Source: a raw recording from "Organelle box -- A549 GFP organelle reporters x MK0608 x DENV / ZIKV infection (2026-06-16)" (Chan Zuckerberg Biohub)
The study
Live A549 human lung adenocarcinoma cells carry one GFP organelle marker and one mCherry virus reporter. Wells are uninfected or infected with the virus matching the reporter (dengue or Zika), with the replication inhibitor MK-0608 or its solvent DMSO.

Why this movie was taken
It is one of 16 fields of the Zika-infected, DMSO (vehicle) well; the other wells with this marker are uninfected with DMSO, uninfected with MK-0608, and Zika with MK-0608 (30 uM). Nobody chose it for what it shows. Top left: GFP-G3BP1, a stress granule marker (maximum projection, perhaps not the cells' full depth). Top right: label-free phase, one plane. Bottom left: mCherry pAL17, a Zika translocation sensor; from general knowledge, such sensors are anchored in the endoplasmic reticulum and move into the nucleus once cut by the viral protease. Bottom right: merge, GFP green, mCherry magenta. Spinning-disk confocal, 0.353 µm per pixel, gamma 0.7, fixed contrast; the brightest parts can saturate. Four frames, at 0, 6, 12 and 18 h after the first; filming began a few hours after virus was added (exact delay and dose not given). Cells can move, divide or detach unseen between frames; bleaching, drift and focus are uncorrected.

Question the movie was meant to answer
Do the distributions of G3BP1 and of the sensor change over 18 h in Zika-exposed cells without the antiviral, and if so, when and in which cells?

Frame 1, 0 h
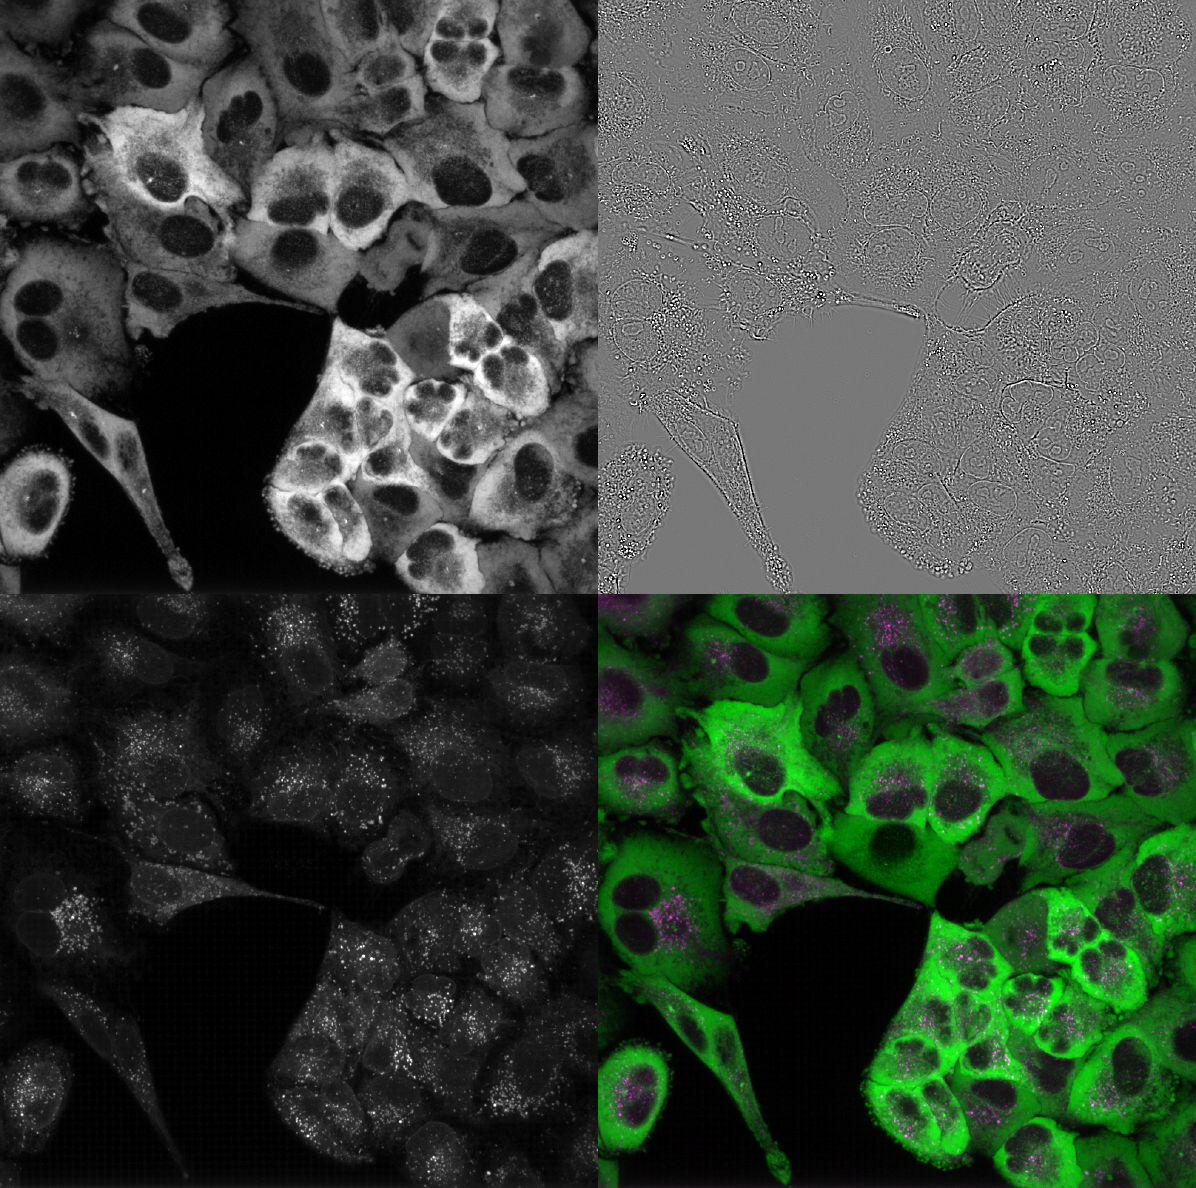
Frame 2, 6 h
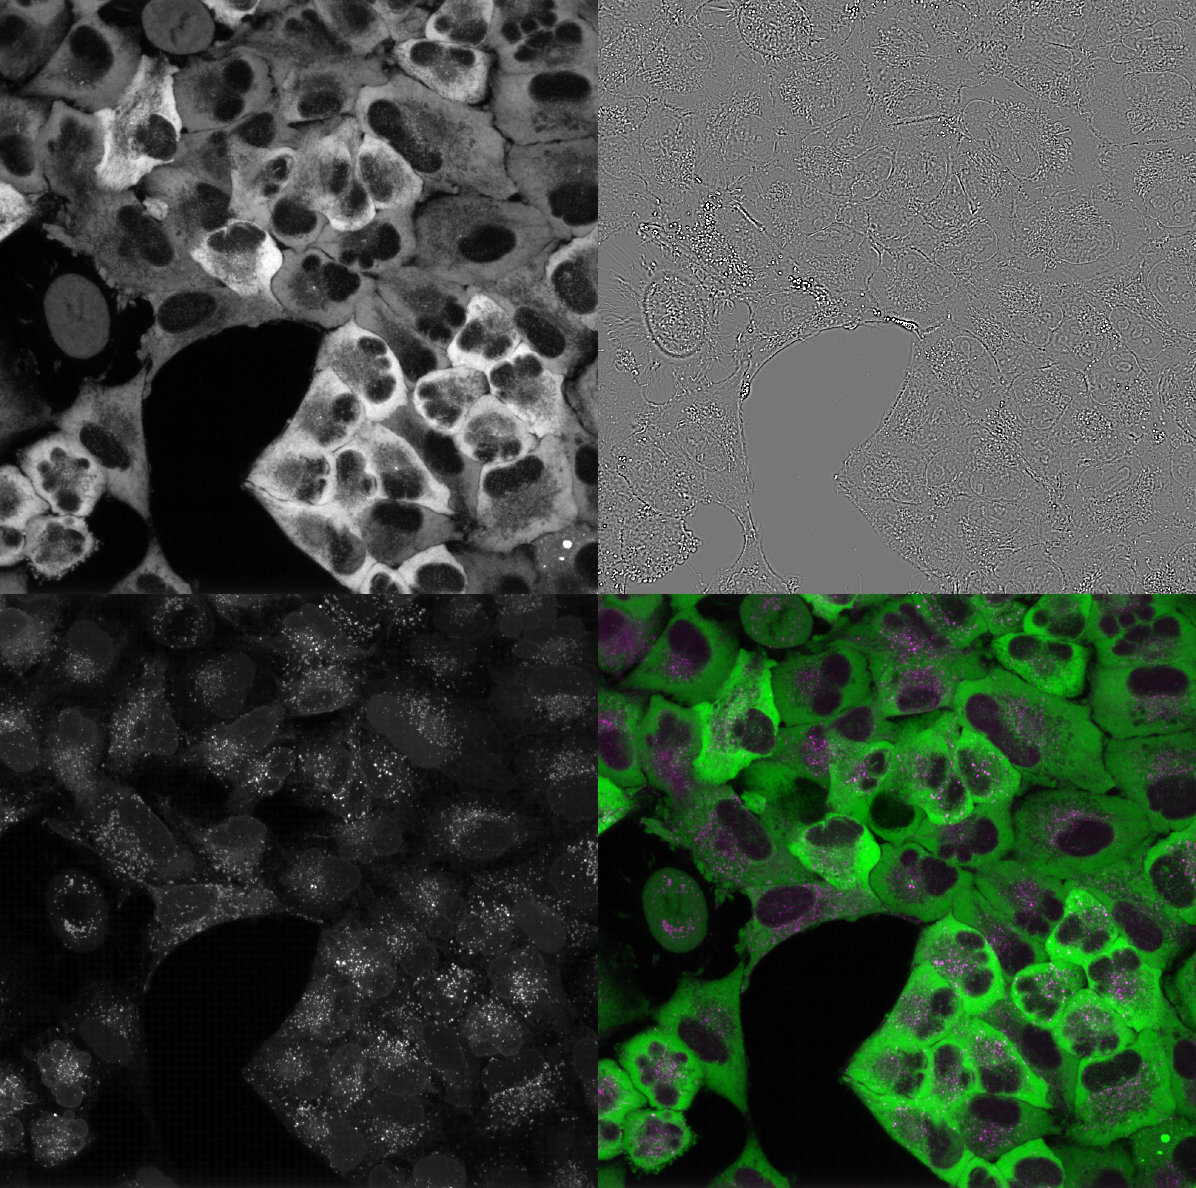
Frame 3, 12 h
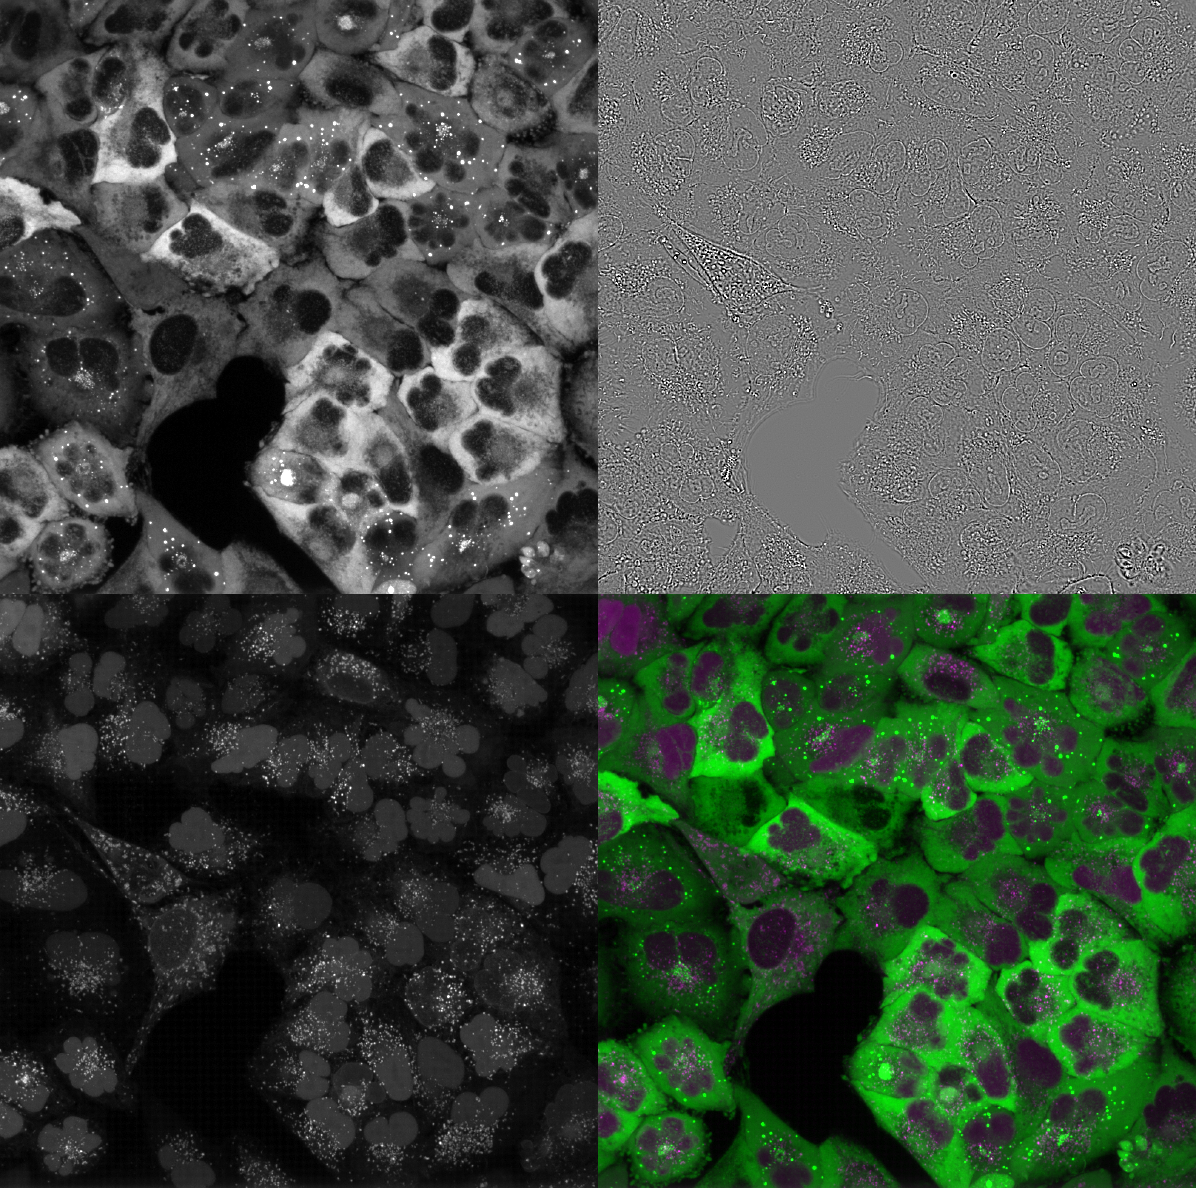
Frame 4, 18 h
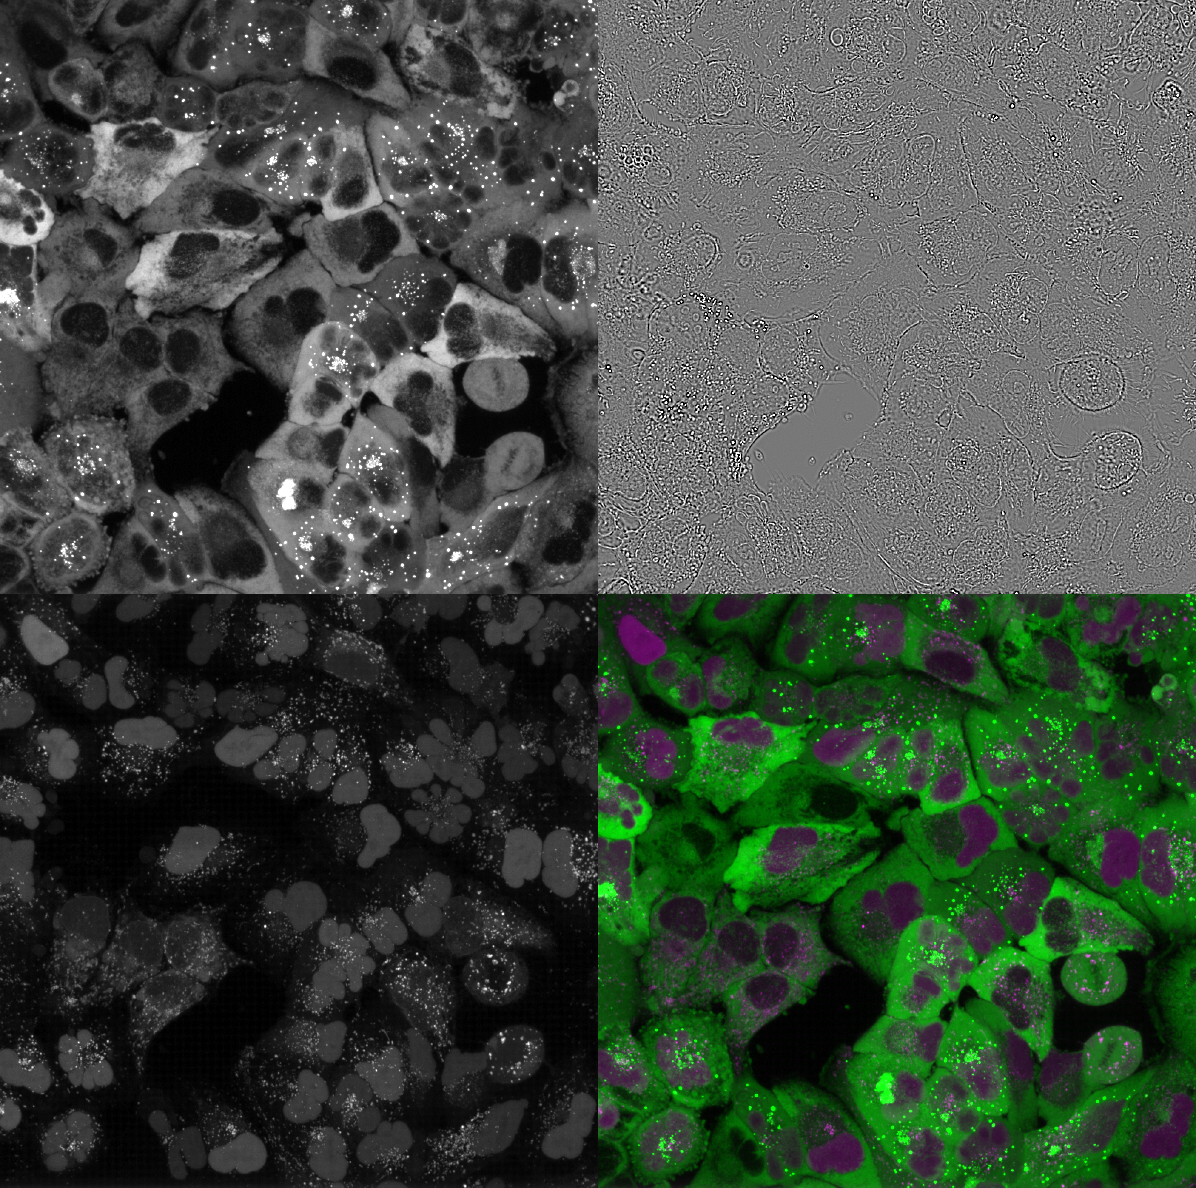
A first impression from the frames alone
One infected cell can hold two G3BP1 condensate populations: dispersed peripheral granules and a tight central cluster between nuclear lobes. Seen: from 12 h many granule-bearing cells have separate round granules across the outer cytoplasm plus a compact nest of puncta in the zone enclosed by the nucleus. By 18 h the nests are as bright as the peripheral granules or brighter. Established: Zika replicates on perinuclear ER, and flavivirus RNA and capsid can bind G3BP1. Inference: the nest could be G3BP1 recruited to replication or assembly sites, or ordinary stress granules carried along microtubules to the centrosome. If the two sets differ in composition, counting all spots as stress granules mixes an antiviral response with viral use of G3BP1.

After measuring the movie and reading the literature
Zika-induced G3BP1 granules are denser centrally
In 40 of 44 hand-picked Zika-infected lung cells the granules of the stress-granule protein G3BP1 were denser around a central point than further out, but flattened images without molecular stains cannot show that these are two kinds of granule, or rule out that cell height adds to the effect.

What cannot be shown comes first. Whether two kinds of G3BP1 granule exist is untested: there are no stains for viral RNA, poly(A) RNA or the centrosome, no arsenite control and no z-stack. Against random placement, spots were significantly clustered in only 9 of 44 cells at 12 h, though saturated nests are undercounted.

What is seen: in this Zika vehicle field, G3BP1 granules appear between 6 and 12 h. Scattered round granules and a compact group of fine puncta, in the bay or ring of the lobed nucleus, occur in the same cell. Filtered spot groups rose from 0 to 9 to 22 in the main field, with similar rises in two further fields of this well and none in one uninfected field; a looser detector did find a few in control fields. Around the focus of the red reporter's puncta, granule density was higher within 4 um than beyond 6 um in 40 of 44 hand-picked cells, median 3.75-fold. The foci were searched near hand-set centres, so selection may inflate this. So may the maximum projection, which stacks granules from all depths; its diffuse brightness is not a measure of height, so thickness is not excluded. Consistent bleed-through is unlikely.

Brightness is undecided. Contrast including saturated spots is lower in nests, and lower inside in 28 of 42 cells; fitted amplitude of unsaturated spots is higher in nests, and more nest spots saturate at 18 h. Nest spots fitted slightly narrower in the pooled data and a two-component mixture fitted better, both in favour of two classes, but widths are near 1.5 pixels and many spots are excluded.

The antiviral comparison is a lead only. Five MK-0608 cells had a median ratio of 1.11, against 3.75 (p=0.0095), yet three of five were denser centrally, one 3.21-fold, and the disc-mass measure ran the other way without significance. They were taken at 18 h, the vehicle cells at 12 h, one well each.

The nearest paper opened, PMC6613768, reports strong G3BP1-dsRNA colocalisation in Zika-infected Huh7 cells. PMC10830107 reports no G3BP1 enrichment in replication organelles in RNase L-deficient A549. PMC13288479 places Zika replication vesicles at the A549 microtubule-organising centre. What may remain new is the coexistence of both arrangements in live A549 cells over time.

My commitment: granules concentrated in the virus-remodelled juxtanuclear zone, about 65%, with gathering of ordinary granules (40%) likelier than viral recruitment (25%). Spot counts here should score the central zone separately.

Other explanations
1. Distinct G3BP1 population at replication/assembly sites (25%). For: slightly narrower, higher-amplitude fitted spots and two-component mixture; a few examples, not counted, of nests with few outer granules; MK-0608 cells had lower central ratio (median 1.11 v 3.75, p=0.0095) and lower count ratio to random (0.95 v 1.13, p=0.012). Against: only 5 drug cells, compared at 18 h with vehicle at 12 h; 3 of the 5 were denser inside and 1 reached 3.21-fold, with pooled density 0.064 at 0-2 um v 0.038 at 6-8 um; share of granule mass in one 4 um disc was higher with drug (0.39 v 0.29, p=0.32); PMC10830107 saw no G3BP1 enrichment in ZIKV replication organelles.
2. Ordinary granules gathered or trapped at the MTOC/aggresome (40%). For: coexisting outer granules, near-equal size, documented aggresome-like body. Against: no inward movement could be seen at 6 h intervals; outer granules not visibly depleted (not counted).
3. RNase L-dependent bodies outside plus stress granules or viral-RNA condensates centrally (12%). For: small round granules in A549. Against: described as generally mutually exclusive; no composition data.
4. Aggresome of GFP-G3BP1 (8%), best for two saturated blobs at 12 h (y477,x288; y590,x390). No test.
5. Projection, saturation or cell selection makes the enrichment (15%). For: all depths are stacked; central diffuse GFP is above its surroundings (0.253 v 0.169-0.185 nest-centred; 0.212 v 0.181); hand-set centres. Against: compact nests with steep edges and scattered outer granules in the same cell.

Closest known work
Nearest opened: PMC6613768: ZIKV in fixed Huh7; strong G3BP1-dsRNA colocalisation, some with NS5, also with E; stress granules in about 10% of cells. Caption of Fig. 5A suggests the nearest image. Left as possibly new: nests and scattered granules together in single live A549 cells over time; the passages read do not describe this.
PMC10830107 (opened): ZIKV in A549 RNase L-knockout; viral RNA depleted from stress granules, G3BP1 not enriched in replication organelles. Same cell type and virus; different genotype, fixed, contrary result.
PMC13288479 (opened): ZIKV/WNV vesicles and ER gather at the MTOC in A549; G3BP1 granules shown for WNV (Fig. 2J). Same place; G3BP1 nests not described in passages read.
PMC7008361 (opened): RNase L bodies distinct from stress granules; not ZIKV nests in passages read.
Abstract only: PMC10754076 (perinuclear flavivirus compartments, independent of microtubules), PMC12282152 (arterivirus recruits G3BP1 to replication sites), PMC5066959 (rabies stress granules close to viral factories).

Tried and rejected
First detector (absolute threshold) picked up texture. The second also marked edges and found a few groups in control fields; roundness filter added. Nest-centred profile is circular, so mCherry-centred profiles were used, still hand-guided. Diffuse GFP as a thickness control: rejected, maximum projection. Size and amplitude as class markers: resolution and saturation limits. Largest 4 um group as share of spots: 0.30 vehicle v 0.22 drug, no test. Disc mass: no separation, opposite direction. A rerun with centres set without sight of nests was not done, for lack of calls. Uninfected MK-0608 fields not opened. Granule-bearing cells chosen by hand.

